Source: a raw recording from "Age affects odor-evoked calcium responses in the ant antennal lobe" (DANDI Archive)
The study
The authors use two-photon calcium imaging in living clonal raider ants (Ooceraea biroi) to ask whether odour coding in the antennal lobe differs between young, nurse-like ants (about two weeks old) and older, forager-like ants (about two months old). Ants received five general odorants, two alarm pheromones or paraffin oil solvent.

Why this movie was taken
It is one recording of many, not chosen for what it shows. An 18-day-old line B worker was given 48% ethylpyrazine, a general odorant, triggered from 2.4 to 7.4 s. GCaMP6s (brighter when calcium rises) is in Orco-positive olfactory sensory axons in the glomeruli. Right lobe; up lateral, right anterior. Top row: mean of four planes 25-70 µm deep; bottom: four planes 85-130 µm deep. Left: fluorescence, with separate contrast per row. Right: dF/F against the first three volumes (dark grey none, brighter a rise, black a fall). 40 volumes, 1.21 s apart, 0 to 47.18 s; 0.385 µm per pixel. Only 8 of 33 planes are used, so some glomeruli are missed. Planes were aligned in x and y only: depth shifts can cause flicker or lobe-wide mottling, and bleaching slow dimming.

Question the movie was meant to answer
Does calcium in the glomeruli change around the odour, and if so where, when and for how long, as distinct from movement or bleaching?

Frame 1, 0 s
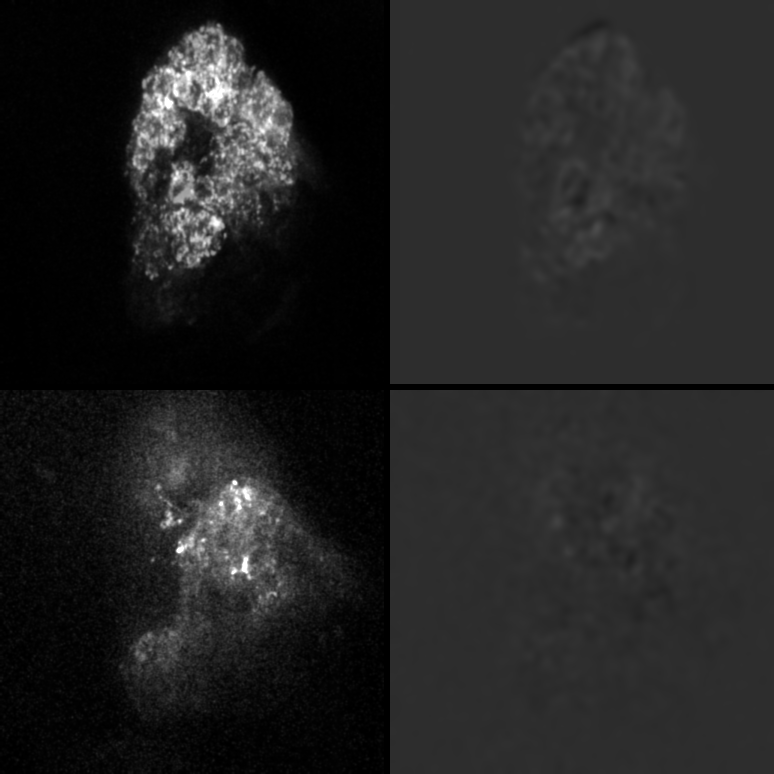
Olfactory sensory neurons in the ant's antenna send their axons into the antennal lobe, where, as known from other work, axons sharing one receptor generally converge on one glomerulus, and this species has roughly 500. An odorant opens the receptor-Orco cation channels, the neurons spike, and calcium enters their terminals. GCaMP6s here reports that presynaptic calcium, while the projection neurons and local interneurons that receive and shape the input are unlabelled. The experiment asks which terminals ethylpyrazine will recruit, and for how long.

In the shallower planes, labelled terminals form closely packed, granular glomeruli around a dark core, probably unlabelled neurites or tracts, with a rounded cluster toward the medial-posterior side. Deeper, the labelled neuropil is fainter and studded with bright spots, perhaps axon bundles or indicator-rich varicosities, and a separate dim glomerular region lies medial and posterior. Resting brightness mixes indicator amount, axon density and depth with calcium, so it does not rank glomeruli by activity.

The odour is still 2.4 s away and the terminals are at rest: dF/F is near zero throughout. The faint mottling, strongest around the medial-posterior glomeruli, has paired light and dark edges, suggesting slight tissue movement rather than firing, and this volume itself contributes to the baseline.

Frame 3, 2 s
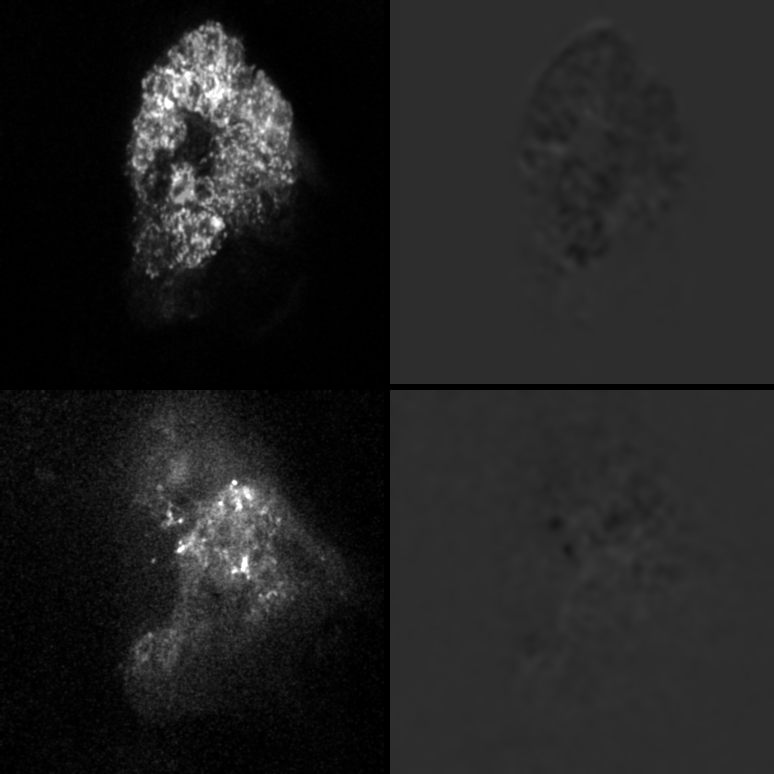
The sensory terminals are still at rest: no glomerulus gains calcium as a unit in these first three volumes. What changes is a faint, patchy dimming across the shallower lobe, strongest in the medial-posterior cluster, with fine light and dark streaks that cut across glomeruli. Receptor-driven calcium entry should instead brighten whole glomeruli, each filled by axons sharing a receptor.

The lobe has probably shifted slightly in depth. In the deeper planes, the medial-posterior glomeruli now show clearer rounded outlines, as if sectioned at a different level, while their dF/F stays near zero. Bleaching may add to the dimming, and because these three volumes form the baseline, slight brightness at the start must be balanced by darkness later.

The odour valve is triggered at about this volume, but vapour must still travel to the antenna and reach the receptors, so silence here says nothing yet about ethylpyrazine sensitivity.

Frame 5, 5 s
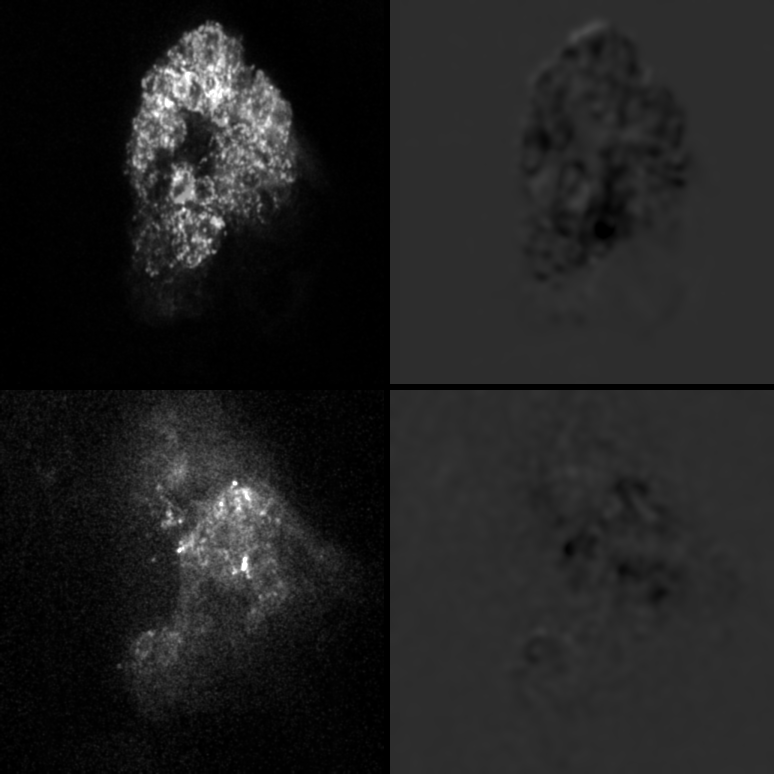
The sensory terminals still show no clear calcium rise about 2.4 s after the odour trigger: no whole glomerulus brightens at either depth. Instead, the lobe probably moved. Little changes in the volume at about 4 s beyond weak, mixed mottling, then dF/F falls over much of the shallower neuropil within one volume. The fall is deepest in a compact patch where the medial-posterior cluster meets the rest of the lobe. A thin rise along the lateral edge, and dark outlines around some glomeruli, fit tissue sliding or tilting through the optical planes. In the deeper planes, the losses are patchy and fall partly on the bright puncta, which depth shifts affect strongly.

Bleaching is too gradual to explain this step. Real inhibition, with ethylpyrazine suppressing spontaneous firing or local interneurons reducing presynaptic calcium entry, remains possible for the compact patch. Inhibition should hold to a glomerulus and follow the odour's time course, whereas movement should reverse or wander.

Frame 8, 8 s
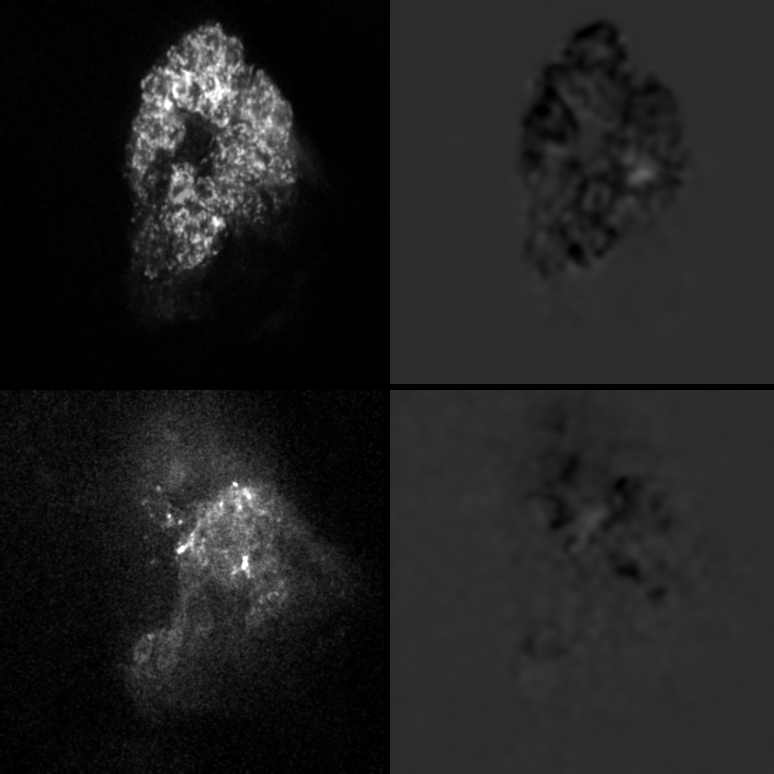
A small group of sensory terminals on the anterior side of the shallower lobe may now be gaining calcium, the first candidate odour response. The rise is faint at about 7 s and a distinct, compact patch by 8 s, just after the valve closes. Slow vapour delivery could explain such lateness, but the lobe evidently moved again in the same volume. Losses deepen along its lateral and posterior sides, outline many glomeruli, and accompany a changed texture in the medial-posterior cluster. A depth shift could therefore bring brighter terminals into the imaged planes without any firing. The weaker, ragged rise in the deeper neuropil lies between losses and looks more like displacement.

The compact dark patch persists through 6 s, then spreads and breaks up, with the deepest loss shifting further medial and posterior. That wandering weakens the case for inhibition of one glomerulus. A true response in the anterior patch should hold its place and decay smoothly while the surrounding mottling shifts.

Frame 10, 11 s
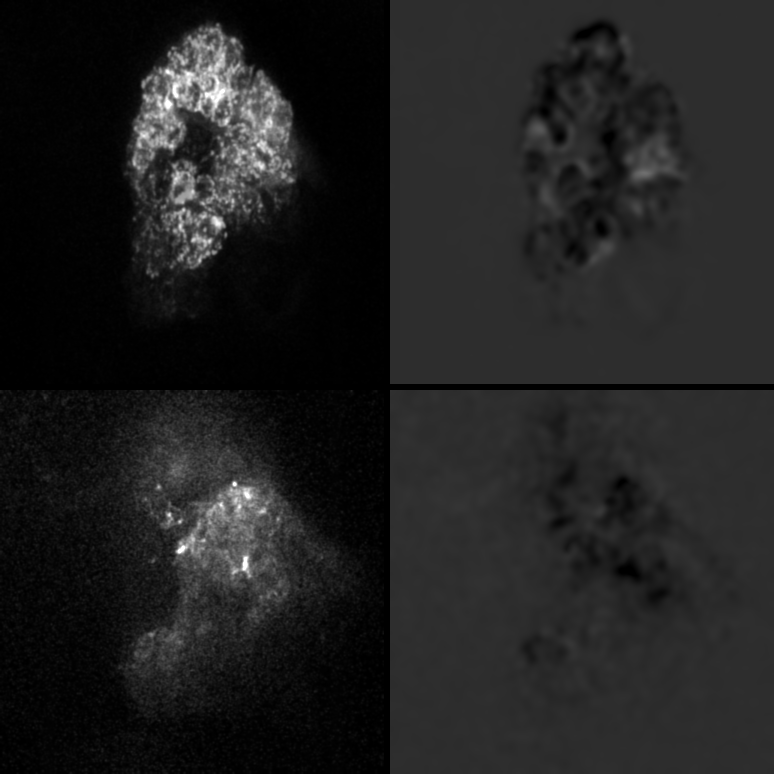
The anterior terminals now make a stronger case for a calcium response. Their patch keeps its place through 10 and 11 s and widens laterally and toward the anterior edge, with a fairly sharp medial border, while the starting focus no longer stands out. It now looks broader than a single glomerulus, so ethylpyrazine may be recruiting several neighbouring receptor types. Growth more than 3 s after the valve closes could reflect lingering vapour, continued firing or slow GCaMP6s kinetics.

Movement still complicates this reading. By 11 s the shallower glomeruli show clearer rims around darker centres, while the medial-posterior glomeruli in the deeper planes lose definition, as expected if the lobe shifted in depth again. New rises along the posterior edge and at the medial tip of the medial-posterior cluster lie directly beside losses, so they are probably displacement. The weak deeper rise has faded, leaving mainly losses. A smooth decay in the anterior patch would support firing; a sudden drop along with its surroundings would favour movement.

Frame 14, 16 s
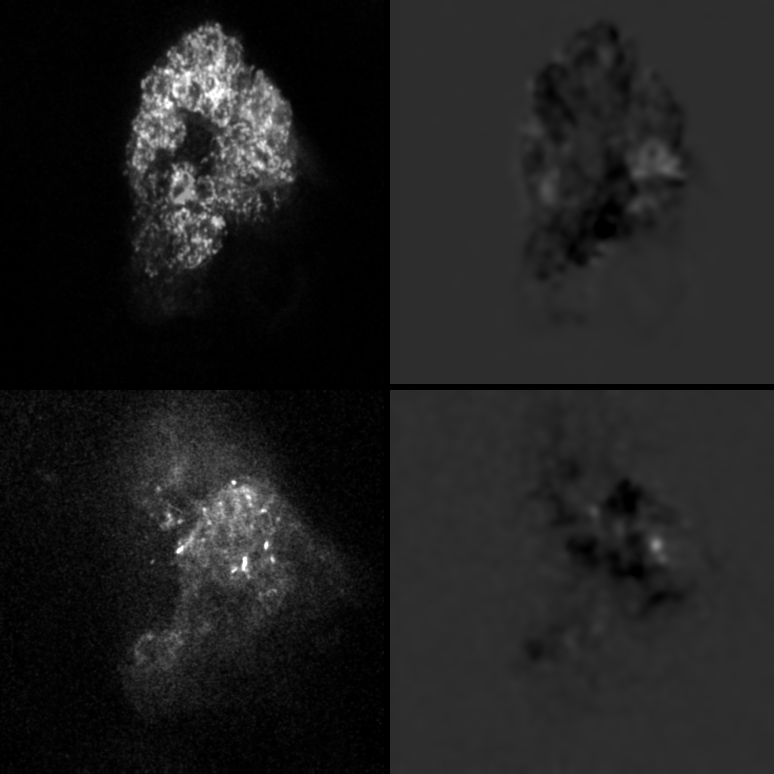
The anterior terminals still hold their raised signal, which has neither spread nor clearly decayed about 8 s after the valve closed. The patch stays in place while its surroundings change: the rims around neighbouring glomeruli fade by 13 s, then losses deepen again at 15-16 s between it and the medial-posterior cluster. That independence favours calcium. GCaMP6s alone should not hold a signal this long after firing stops, so the sensory neurons would probably have to keep firing, perhaps to lingering vapour. A lasting depth offset could also produce this plateau, and the dark line along the patch's medial edge fits displacement. The patch now contains a ring with a dimmer centre, possibly a glomerulus whose terminals lie mostly around its rim.

The dark spot beside the cluster weakens and returns as the tissue shifts, again arguing against odour-driven inhibition. Deeper, the puncta that brighten abruptly on the anterior side at 16 s probably moved into the imaged planes, since nearby losses deepen and the medial-posterior glomeruli regain their outlines in the same volume.

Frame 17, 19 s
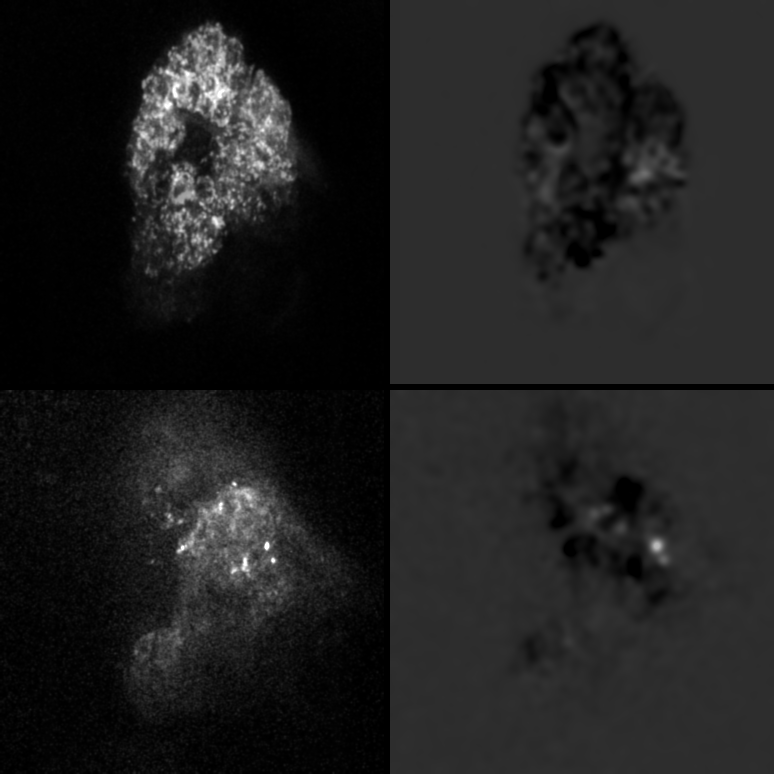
The anterior terminals remain elevated about 12 s after the valve closes, while the rest of the shallower lobe swings around them. Losses deepen laterally at 17 s, ease across most of the neuropil at 18 s, then return more strongly at 19 s. Neither bleaching nor odour-driven inhibition should reverse that way from one volume to the next, so movement is the better explanation. A spot medial to the patch appears only at 18 s and is probably displacement too.

By 19 s the patch is more broken, with its strongest part now on the medial-posterior side. Terminals in neighbouring glomeruli may be recovering at different rates, but movement could also fragment the signal, so this is not yet a clear decay.

Deeper, the anterior puncta stay bright and lie directly beneath the patch. They might be axons supplying it, making displacement alone less certain than I suggested at 16 s. However, the medial-posterior glomeruli blur again by 19 s, so depth shift remains likely.

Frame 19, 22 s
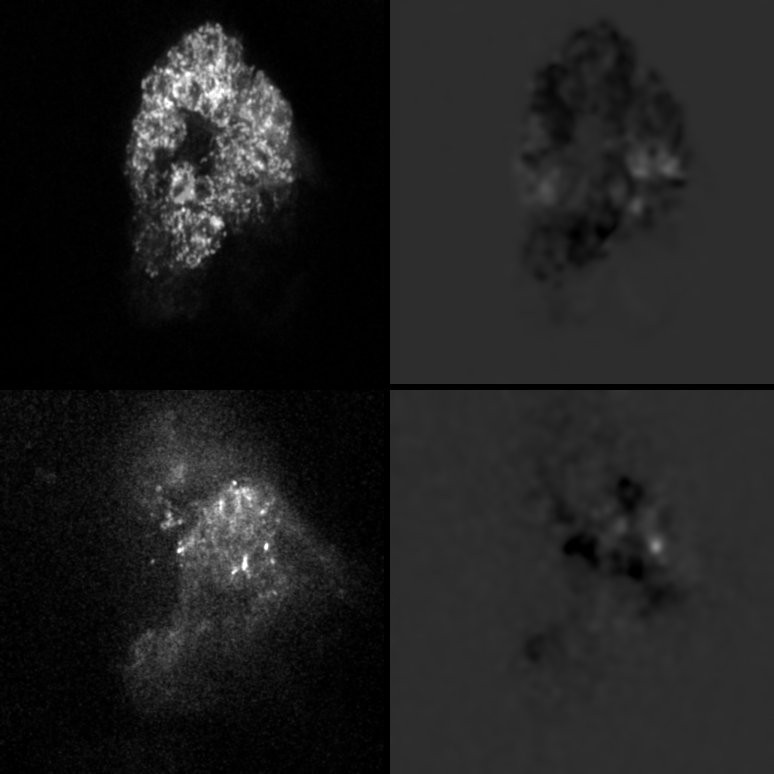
The anterior sensory terminals still carry a raised calcium signal nearly 15 s after the valve closed, while the lobe's movement redraws its outline. At 21 s the rise spreads fairly evenly around a dim centre; by 22 s its lateral part has weakened and two brighter spots remain along the dark medial edge. Averaged over the whole patch, however, the signal barely changes, staying about 21 points of dF/F above the rest of the shallower neuropil. Displacement can move brightness around within the patch, but a steady total beside swinging surroundings fits sustained presynaptic calcium better. The lateral terminals have lost more than the medial ones since 17 s, so neighbouring glomeruli may be recovering at different rates.

The lobe shifts again in that same volume: losses ease across most of the shallower neuropil, and a small spot medial to the patch appears, much as one did during the easing at 18 s. A faint posterior streak also becomes more compact, probably for the same reason. Deeper, the anterior puncta gradually dim while the medial-posterior glomeruli blur further, so depth shift remains the simpler explanation there.

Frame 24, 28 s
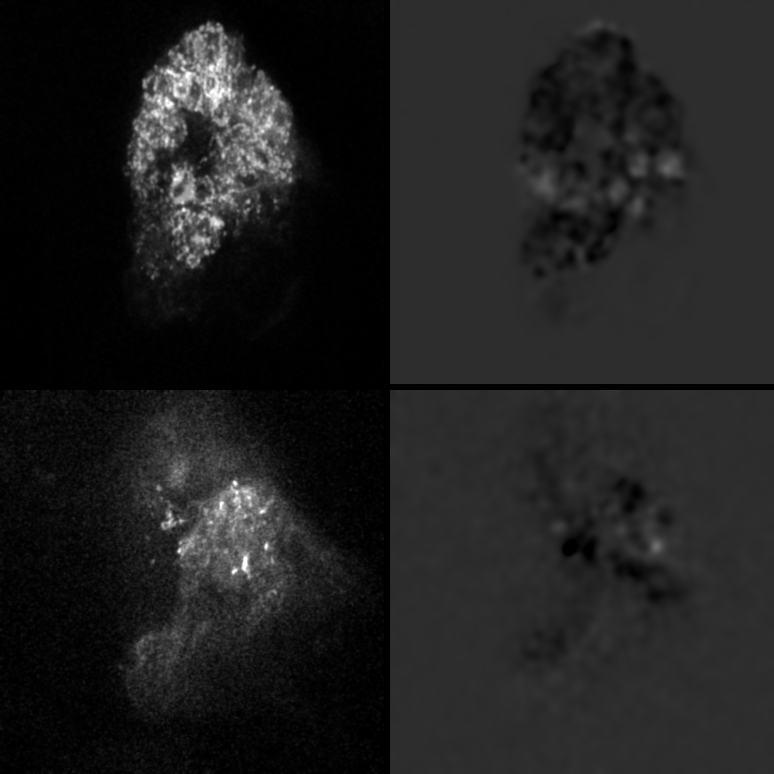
The anterior terminals now begin to recover, some 20 s after the valve closed. Averaged over the patch, their signal falls gradually from about 14% at 23 s to 8-9% at 28 s while the rest of the shallower neuropil hardly changes overall, as expected if presynaptic calcium is clearing. The lateral terminals fall furthest. Their loss leaves two rounded spots along the medial edge, with a dark gap between them from 27 s, probably neighbouring glomeruli that stay active longer. The decline is far slower than GCaMP6s alone would give, so firing has probably tapered off, perhaps as lingering vapour cleared.

Movement sharpens the break. In the 27 s volume the posterior rise strengthens and several small spots appear medially, including one where spots came and went at 18 and 22 s. With no new odour, such a coordinated, recurring pattern probably means the lobe has returned to a similar depth.

Deeper, the medial-posterior glomeruli regain rounded outlines by 28 s, while the anterior puncta's rise is weaker than at 24 s, which also fits a shift.

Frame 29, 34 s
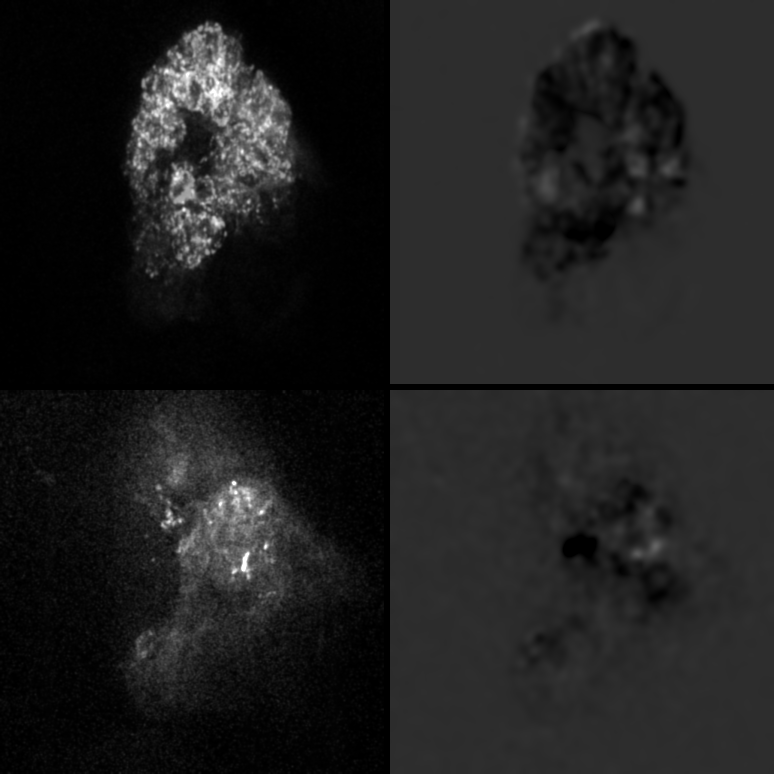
The anterior sensory terminals continue to recover more than 26 s after the valve closed. Averaged over the patch, their excess over the rest of the shallower neuropil shrinks steadily, from about 14 points of dF/F at 29 s to 10 by 34 s. The lateral terminals are now almost level with their surroundings, whereas the medial terminals remain raised as two main spots. Displacement makes those spots flicker on top of the decline: they soften and weaken at 29-30 s, sharpen again in part at 31-33 s, then dim by 34 s, while the posterior rise fluctuates alongside them.

The most abrupt change is a loss that forms at 30 s where the medial-posterior cluster meets the rest of the lobe, near the site of the 5 s fall. It shifts anteriorly at 33 s and back by 34 s. Its return so long after the odour further weakens odour-driven inhibition as the explanation. Deeper, the loss at the posterior edge consolidates as a bright punctum there fades, and the medial-posterior outlines change, probably through the same displacement.

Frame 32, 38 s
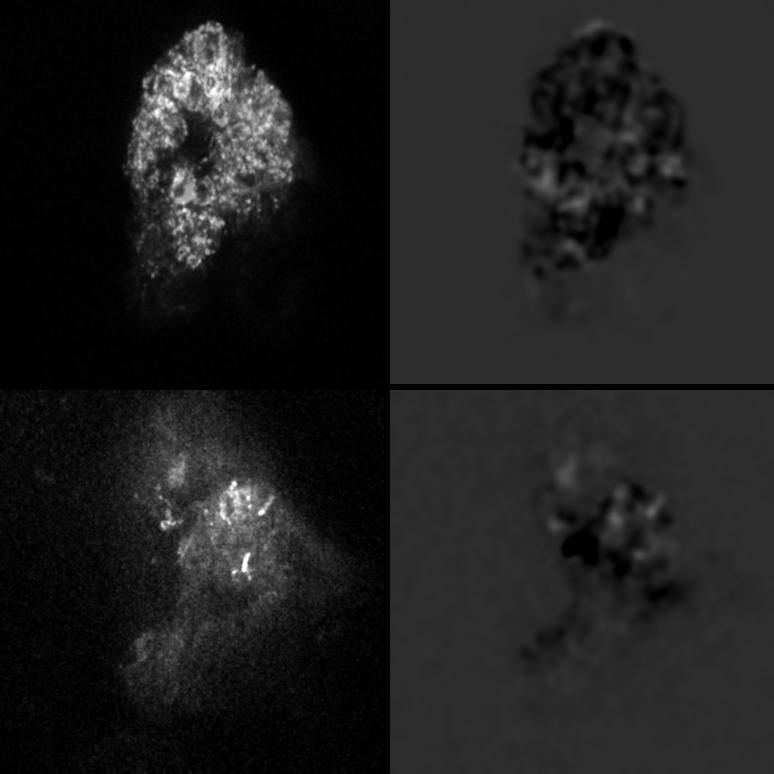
The lobe shifts again, and the terminals show nothing resembling a new odour response about 30 s after the valve closed. The change is abrupt. At 35 s the pattern is much as before, but by 36 s the loss where the medial-posterior cluster meets the rest of the lobe has become a strip along the cluster's anterior edge, and weak rises occupy part of its former place. A new loss deepens on the posterior-lateral side beside a broadened posterior rise. Most of this persists at 38 s, as ring-like glomeruli stand out laterally. Such neighbouring gains and losses fit tissue moving into a different depth or tilt, not sensory axons firing together.

The anterior spots keep their places through this step. That leaves a weak calcium component possible, but a tilt could simply move that region less.

Deeper, a short process sharpens on the lateral side and a weak posterior-lateral rise appears while the medial-posterior outlines blur, probably through the same movement.

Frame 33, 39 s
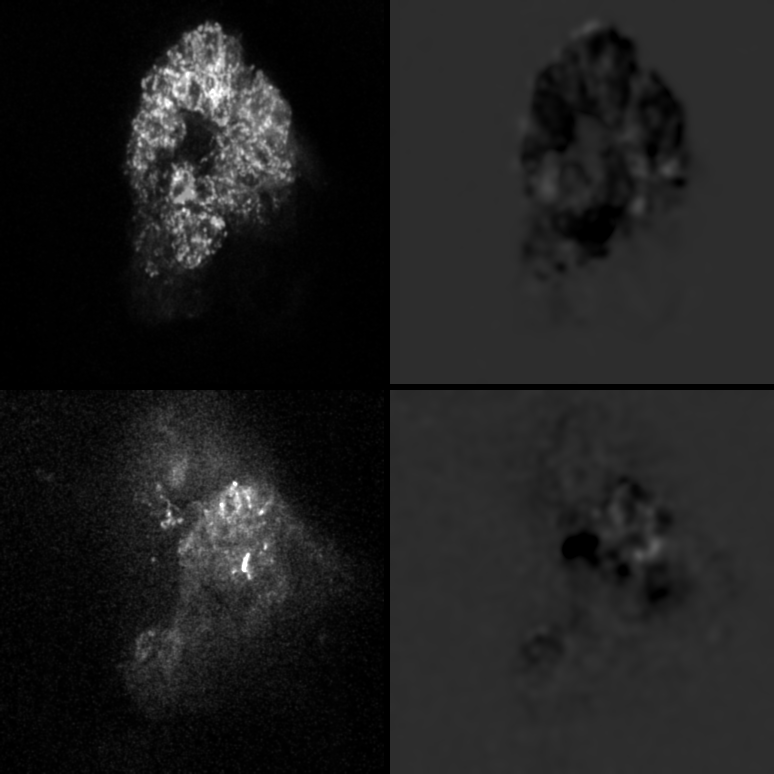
The lobe probably moves again, and the sensory terminals give no sign of odour-driven firing about 31 s after the valve closed. Within one volume, the fine mottling across the shallower neuropil gives way to broader, smoother losses laterally and on the anterior side. The loss along the cluster's anterior edge widens back over the junction with the rest of the lobe, replacing the weak rises there.

The anterior spots weaken in this same volume, together with the posterior rise, while a small spot medial to them persists. Calcium clearance could contribute, but such a shared, abrupt drop is better explained by displacement, so their stability through the 36 s step now counts for less.

Deeper, the short lateral process nearly disappears, the posterior-lateral rise vanishes and the medial-posterior glomeruli regain rounded outlines. This largely reverses the changes I described at 38 s, supporting a depth shift, while the compact posterior loss remains.

